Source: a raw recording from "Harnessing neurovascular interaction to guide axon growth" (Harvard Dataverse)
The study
The authors grow microvessels from human brain endothelial cells (hCMEC/D3, unlabelled) and GFP-labelled human brain vascular pericytes in a collagen/hyaluronan hydrogel inside a microfluidic device, and test their barrier function. No neurons are described in this assay.

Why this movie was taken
It is one of many recordings of a barrier assay in which 4-kDa FITC-dextran is perfused through the gel, outside the vessels, with or without thrombin. This gel was grown without flow (read from the file name) and perfused at 1 µL/min, with no thrombin named; day 5 of culture per the paper. Several stage positions were filmed per device, and a field need not contain a vessel lumen. It is a single confocal plane. Grey is 488 nm fluorescence, in which GFP (bright cells) and dextran (diffuse signal) share one channel; anything that excludes dye would look darker than its surroundings. 61 frames, 60 s apart, 0 to 60 min; 0.82 µm per pixel. Time 0 is the first frame; when perfusion began is not recorded. Contrast is fixed, with gamma 0.7. Frames are not registered, so drift can move cells or take them out of the plane. The view changes abruptly at frame 57, inferred to be a sample or focus shift.

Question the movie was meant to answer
How does dextran signal change over time in the gel and inside any cell structures or lumens present?

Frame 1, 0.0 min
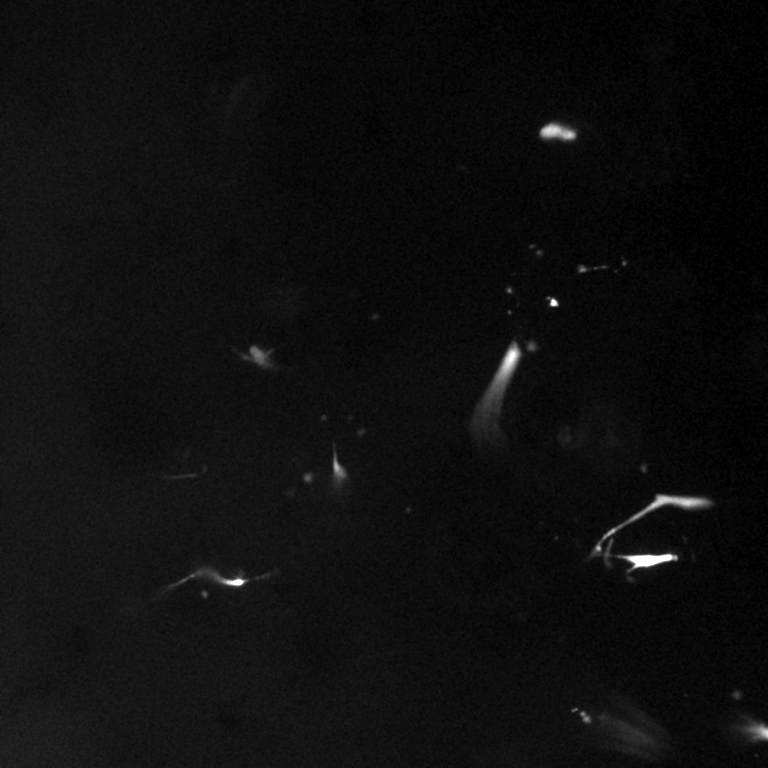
Pericytes carrying GFP sit scattered through a soft collagen/hyaluronan gel, which they share with unlabelled brain endothelial cells. In the brain, pericytes wrap capillaries and support the endothelium, whose tight junctions and low vesicular traffic keep small polar solutes out of the tissue or blood. Here endothelial cells are meant to assemble into tubes with pericytes alongside, and the assay runs from the outside in: 4-kDa dextran, small enough to move easily through hydrated matrix, floods the gel, and a sealed lumen should stay darker than its surroundings while a leaky one fills.

At this moment the gel holds little tracer. Its signal is near black, though slightly higher on the left, which may mean dextran is already arriving from that side; uneven illumination could look the same. The pericytes are spread and elongated, several with long, thin processes, as expected of cells gripping a 3D matrix. Two on the right send processes toward the same spot, perhaps following an unseen neighbour or fibre. Small bright specks nearby are probably cell fragments or cut-through processes. No lumen can be recognised, but with so little dextran around it, an unlabelled vessel would be invisible, so its absence is not yet established.

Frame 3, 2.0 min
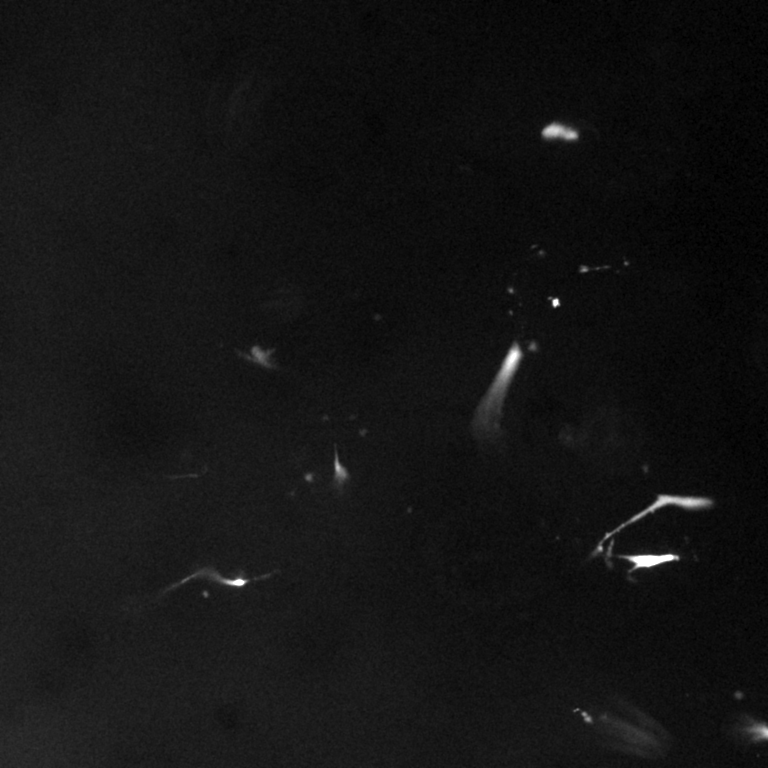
Dextran is entering the gel from the left: the diffuse signal between cells there has risen slightly over these two minutes, while the matrix on the far right is still nearly black. A rise on one side favours arriving tracer over the fixed uneven illumination I allowed for earlier. The pace fits diffusion. A 4-kDa FITC-dextran diffuses at about 135 µm²/s in solution and only slightly more slowly in a dilute collagen gel (PMC3842966). At about 100 µm²/s it would spread roughly 150 µm in two minutes and need tens of minutes to cross this 630-µm field; slow flow through the gel could add to that.

Within the brightening left-hand matrix, a few vague darker patches are becoming easier to see. They may be unlabelled endothelial cells or lumens excluding dextran, but contrast is too weak to tell.

The pericytes keep their shapes and processes. They shift together by about a micron, which is not migration.

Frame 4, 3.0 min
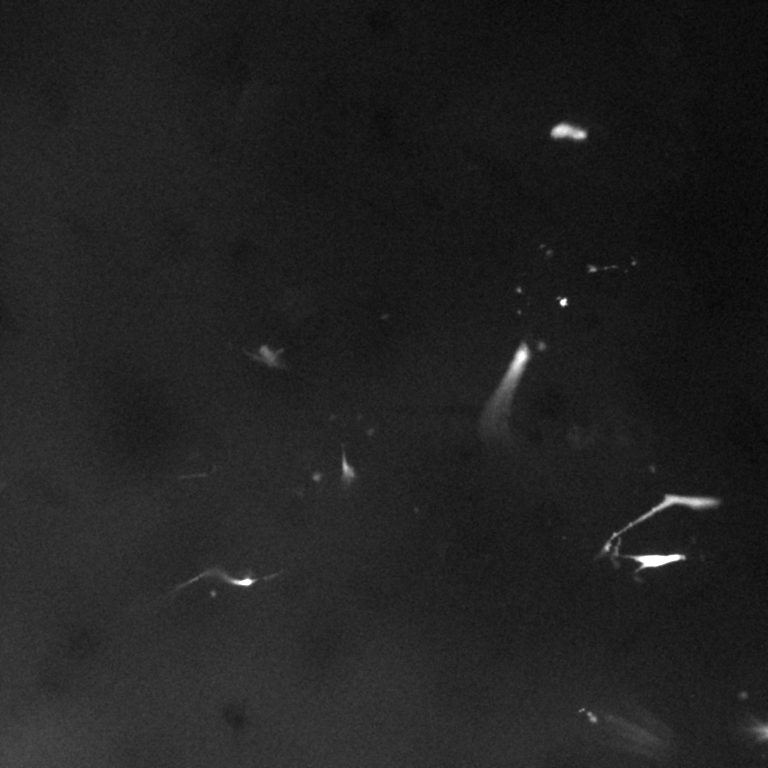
Dextran now reaches the whole gel in this field. In one minute the matrix signal has about doubled, rising clearly on the left and also modestly at the far right, which was almost black. That is faster than my diffusion estimate of tens of minutes to cross the field, so diffusion from the left alone looks too slow.

In the same minute the gel itself moves. Pericytes, specks and dark patches all go about 6 µm to the right, away from the side where dextran enters, by about 7 µm at upper left but only 4.5–5 µm toward lower right. A rigid stage step would move everything equally, so the soft matrix is being pushed and slightly strained. A surge of fluid into the gel would explain both the push and the fast arrival of tracer, though the movie does not record pressure or flow. Supply from above or below this plane could also contribute.

Against the brighter matrix, several soft-edged dark patches stand out better, mostly on the left and near the bottom. The clearest, at lower left, moves with the gel, so it is probably an object excluding dextran: an unlabelled endothelial cell, a cluster or part of a vessel. None shows a wall or continuous tube. The pericytes keep their form and are carried with the gel rather than migrating.

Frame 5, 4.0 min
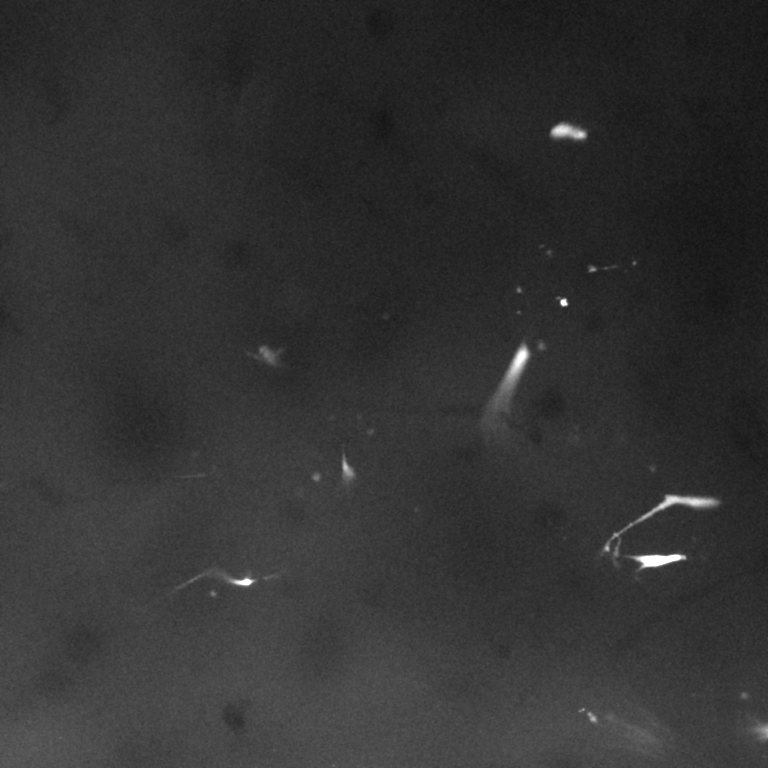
Dextran loads the gel very quickly: the matrix signal nearly doubles again in this minute, and unlabelled structures are starting to appear as shadows within it. The matrix brightens everywhere, including the centre and right, but stays brightest at the left and bottom and dimmest at upper right. My earlier "from the left" is therefore better read as from the lower left, though supply from above or below this plane remains possible.

The gel stays where it was pushed a minute ago, neither moving further nor springing back. A load held on the matrix while tracer pours in fits fluid being driven through it, although this remains an inference.

Beside the blurred end of the long central pericyte, compact dark patches now stand out, with a fainter one below them. They were barely detectable a minute ago, probably because the surrounding dextran was too dilute to outline them. Their size would suit unlabelled endothelial cells or small clusters. A thin dark line left of that pericyte might be a cell process or a narrow cord, but no walled lumen is evident.

The older dark patches remain darker than the matrix, so they have not equilibrated with it. The pericytes hold their shape.

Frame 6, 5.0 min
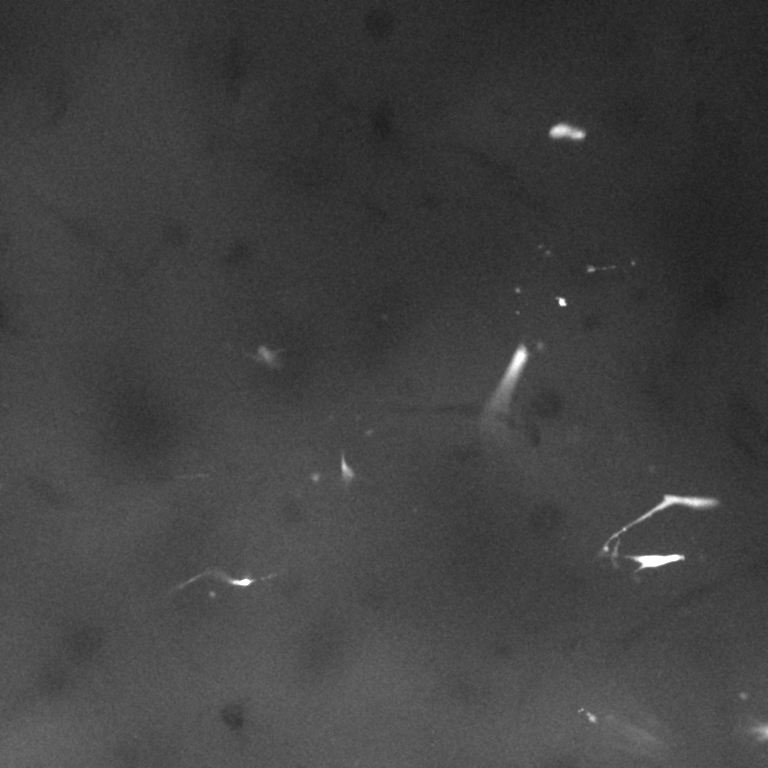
Dextran keeps filling the gel, and the unlabelled structures that exclude it now show shape as well as position. The matrix brightens again across the field, including the right side, while upper right still lags, so the tracer has not evened out.

The thin dark line beside the long central pericyte is now clearer, running roughly 100 µm toward the pericyte's blurred end. Its length and narrowness favour an elongated endothelial process or cord over a rounded cell. On the pericyte's other side, the compact patches resolve into a rounded body about 30 µm across and a smaller, elongated one below it. Pericyte and endothelium may be associated here, but one plane cannot prove contact. Other faint dark streaks are emerging at upper centre and lower right.

Darkness alone cannot separate solid cytoplasm from a sealed lumen, and no wall around a dark interior is visible. The pericytes keep their shapes, shifting together only a micron or two.

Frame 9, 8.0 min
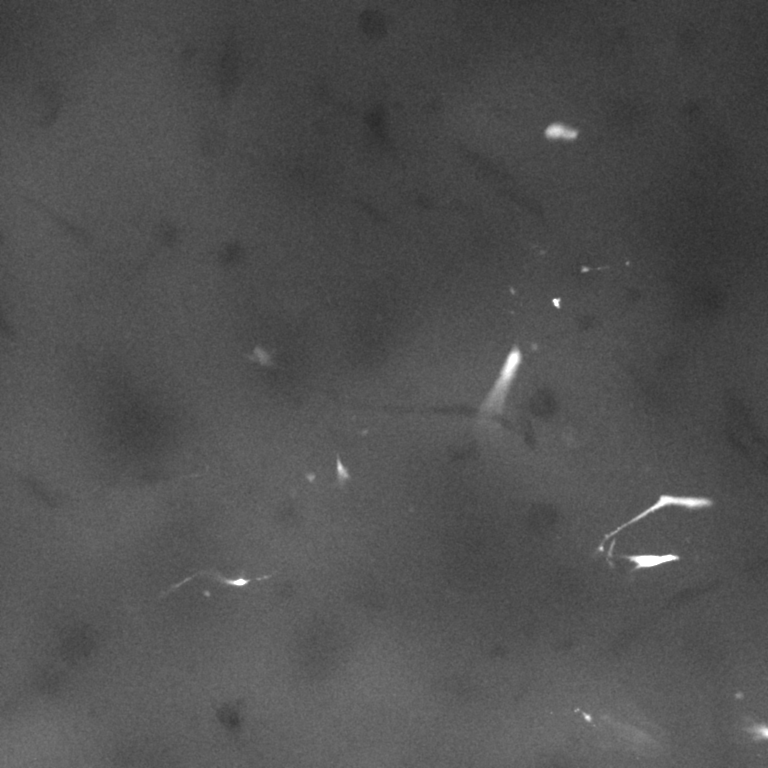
The gel springs part of the way back as fast loading ends. Pericytes and dark bodies together return about 4 µm to the left, most of it in the first minute or so and again slightly more at upper left, so this mirrors the earlier push. At the same time the matrix gains dextran at less than half its previous pace. Recoil together with slower loading suggests that the fluid surge has eased and that diffusion, perhaps with slow flow, carries more of the supply. The early gradient is also flattening: upper right gains proportionally more than the lower left, but still trails it.

The fuller background now outlines several unlabelled structures roughly 100 µm long at upper centre and lower right. Another near the right edge consists of two dark strands with a paler gap between them. These lengths suit stretched endothelial cells or short cords. The dark line beside the long pericyte now seems to pass across that cell's blurred end and join the small elongated body beyond it. I had treated these as separate; they may be one cord about 180 µm long, with the pericyte lying against or above it.

These structures stay darker than the matrix, but none shows a wall around a lumen, so barrier function cannot be judged. The pericytes keep their overall form, with slight focus changes.

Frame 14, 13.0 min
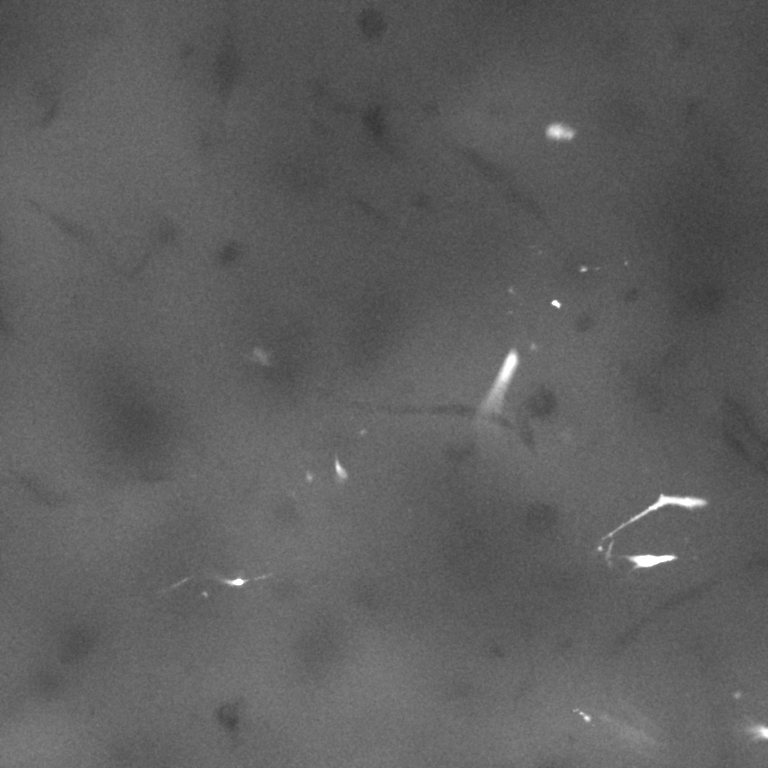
Dextran is still loading, but more slowly: the matrix gains about a quarter over these five minutes, at roughly half the previous pace, and the right side still trails. Flattening gradients drive less diffusion, so this slowdown is expected, but the gel has not reached balance with its supply.

The unlabelled network is outlined more fully. At upper left, a thin dark strand bends into a V and reaches a rounded body, probably an endothelial cell with a long process or two linked cells. The streak at lower right extends toward another at the edge, which suggests a cord.

The structure near the right edge keeps its dark borders, about 17 µm apart, around a paler interior. The interior brightens in step with the matrix and stays at about 85% of it. A sealed lumen filling slowly would catch up over time, so this fits matrix between two strands, an open or leaky space, or out-of-focus dextran; it does not demonstrate a leak.

The pericytes keep their overall form. Part of the lower-left pericyte's process fades while the slanted end of the long central pericyte grows clearer, so slow focus drift is likelier than retraction.

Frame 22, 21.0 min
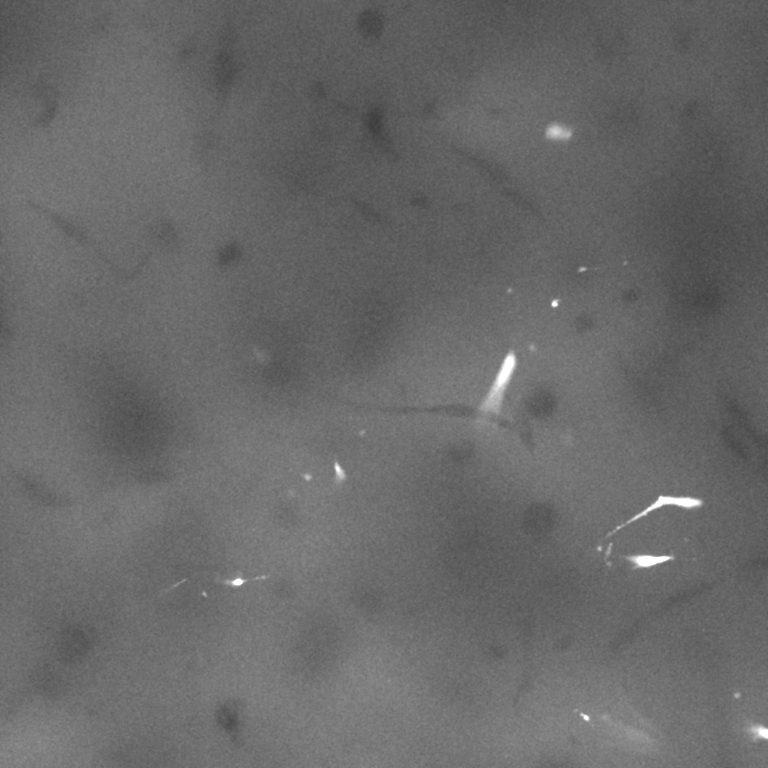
Dextran goes on loading slowly: over eight minutes the matrix brightens by about 15%. The upper right gains more than the lower left, so the remaining gradient shrinks further. The gel is therefore not yet in balance with its supply, and the modest differences left across the field may partly reflect illumination or out-of-focus cells.

The unlabelled cells still exclude tracer. The rounded body beside the long pericyte and another below it stay distinctly dark, as intact cells should, since 4-kDa dextran does not readily cross plasma membranes and endocytosis is slow. Their darkness therefore shows cell exclusion, not a sealed lumen.

The dark line runs more continuously across the pericyte's blurred end, supporting a single cord. A faint strand near the bottom also becomes clearer, probably brought into view by slow focus drift. At the right edge, the paler interior keeps the same brightness relative to the matrix, so it rises with the gel rather than filling late.

The pericytes keep their form. Some cells dim while the long pericyte's slanted end sharpens, which fits focus drift better than retraction, possibly with some bleaching.

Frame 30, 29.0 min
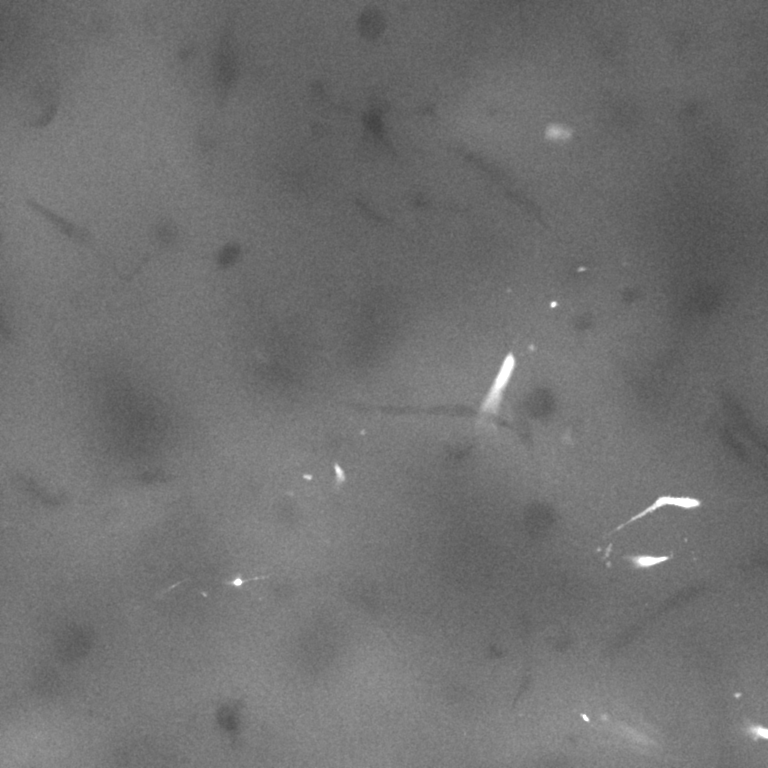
Dextran is still accumulating in the gel: over these eight minutes the matrix brightens by about another 11%, now by a similar proportion in every region. The source, or the gel above and below this plane, is probably still gaining tracer. The pattern of lighter and darker regions hardly changes while the level rises, so most of the remaining unevenness is probably optical: excluding structures above or below the plane, or illumination.

The dark bodies, including the rounded one beside the long pericyte, keep their contrast. That body holds at about 74% of the signal around it, much of which is likely out-of-focus dextran above and below the cell. If freely permeable, a body of this size would equilibrate within seconds to tens of seconds, so a barrier to the tracer persists, most simply intact plasma membranes. This still says nothing about endothelial junctions, because no sealed lumen is identified.

At upper left, the outer limb of the V-shaped strand becomes more distinct while its bend stays as it was. Fine pericyte processes and specks dim, so a slow focus drift is likelier than retraction or growth. At the right edge, two dark strands still flank matrix-like signal, without settling whether they enclose a lumen. The pericyte bodies show no clear migration.

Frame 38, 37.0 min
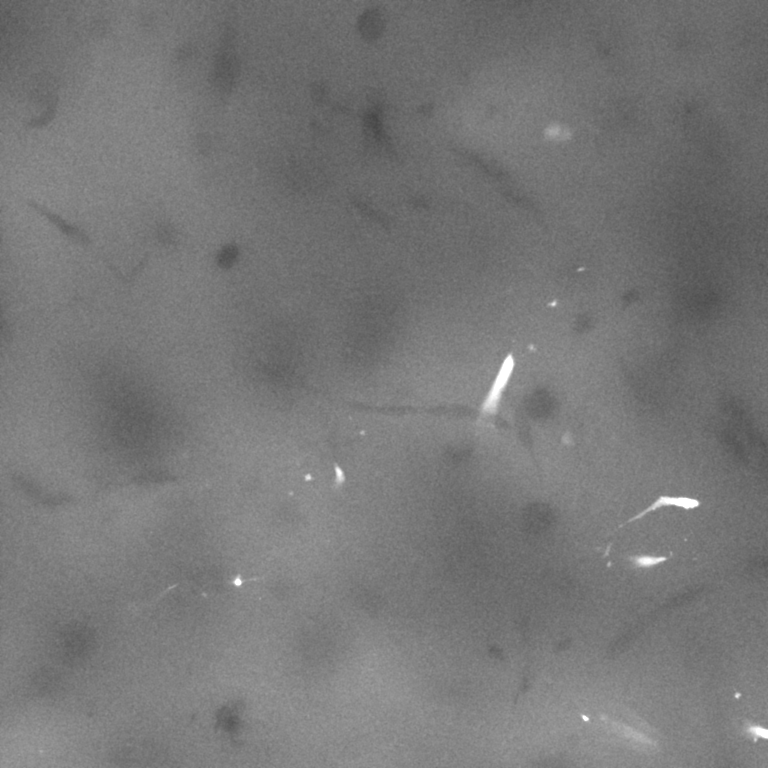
Dextran continues its slow climb: the matrix brightens by about 9% over these eight minutes, again nearly evenly across the field, so the gel is close to its supply but not yet in balance with it. The excluding bodies, including the rounded one beside the long pericyte, keep the same contrast. Tracer has now surrounded them for about half an hour without visibly filling them, as expected of cells with intact membranes.

The unlabelled cells keep their shapes, while a few parts become better defined. The V's outer limb and the thin strand near the bottom gain contrast, whereas the part of the cord next to the long pericyte loses some. Beyond that pericyte, the small elongated body carries a thin tail, reaching roughly 60 µm in total, but the tail is only as dark against the gel as it was before. Meanwhile fine pericyte processes on the right dim and the long pericyte's slanted end sharpens. Gains and losses together fit a slow focus drift better than coordinated sprouting and retraction.

At the right edge, the paler interior still rises only in step with the matrix, so it gives no evidence of a lumen filling.

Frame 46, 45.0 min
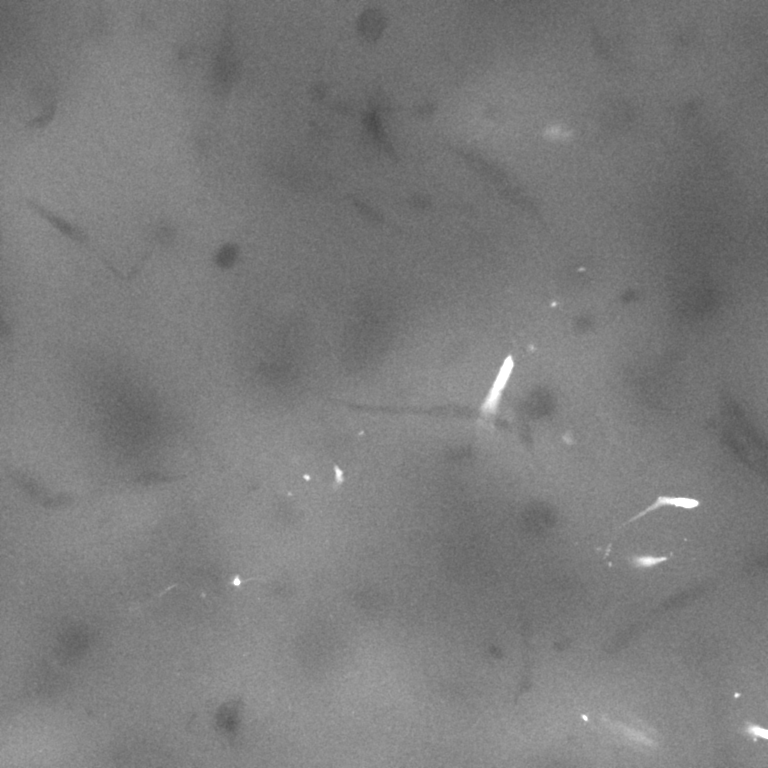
The gel now comes into balance with its dextran supply: the matrix gains a last 5% or so, nearly all of it before 43 min, and then holds steady. Slow focus drift eases over the same minutes, so it may have contributed slightly to the rise. The rounded bodies still exclude tracer at unchanged contrast, so their membrane barrier shows no sign of failing.

The thin tail of the small elongated body beyond the long pericyte persists at about the same contrast, with flickers no larger than the image noise. It gives no evidence of growth. At upper left, the outer limb, bend and inner limb of the V form a nearly continuous line toward the rounded body, strengthening the case for one process-bearing cell or linked cells.

The right-edge structure keeps its two dark streaks and slightly paler gap. This could be adjacent elongated endothelial cells or an obliquely cut cord; no enclosed lumen or late filling is evident. The pericytes hold their form and position, showing no clear migration or contraction.

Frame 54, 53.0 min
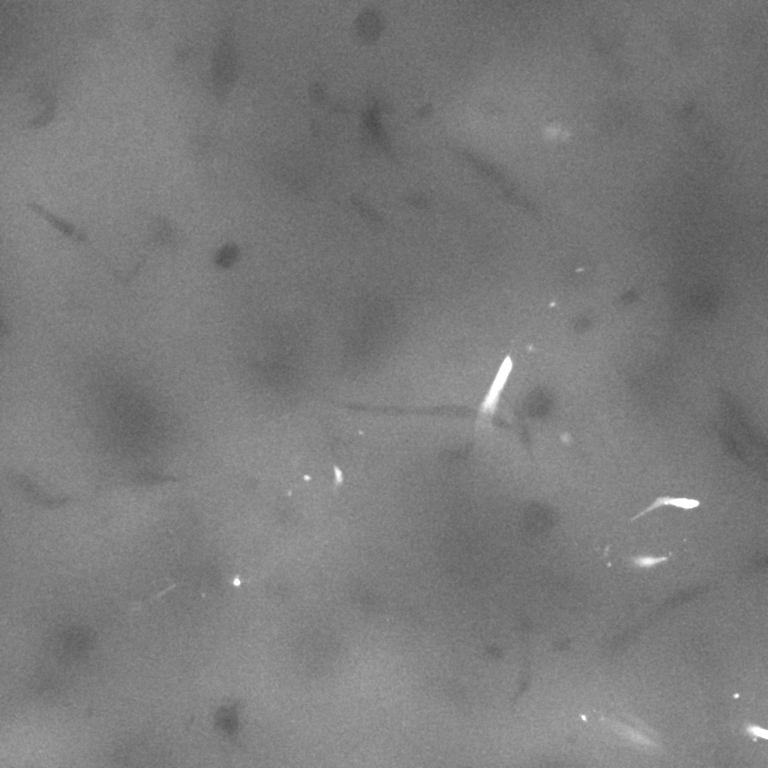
The gel remains at its dextran plateau, with matrix signal steady to within about 1% over these eight minutes. The rounded bodies still exclude the tracer, so there is no visible sign of cell membranes failing.

The unlabelled cord beside the long pericyte is an even strand up to the pericyte's blurred end, while a faint GFP haze continues past the crossing. The pericyte therefore probably slants out of the plane as it passes over or under the cord. That fits close association, but cannot show contact or wrapping. The cord is uniformly dark across its width without a resolved wall or paler core, so solid endothelial processes and a narrow dye-free lumen remain equally possible.

The right-hand pericyte's fine process looks shorter, but its visible tip varies back and forth within minutes because it is barely brighter than the gel, so retraction is not shown. The V and the other unlabelled cells keep their shape and contrast. The right-edge structure still shows no filling lumen.

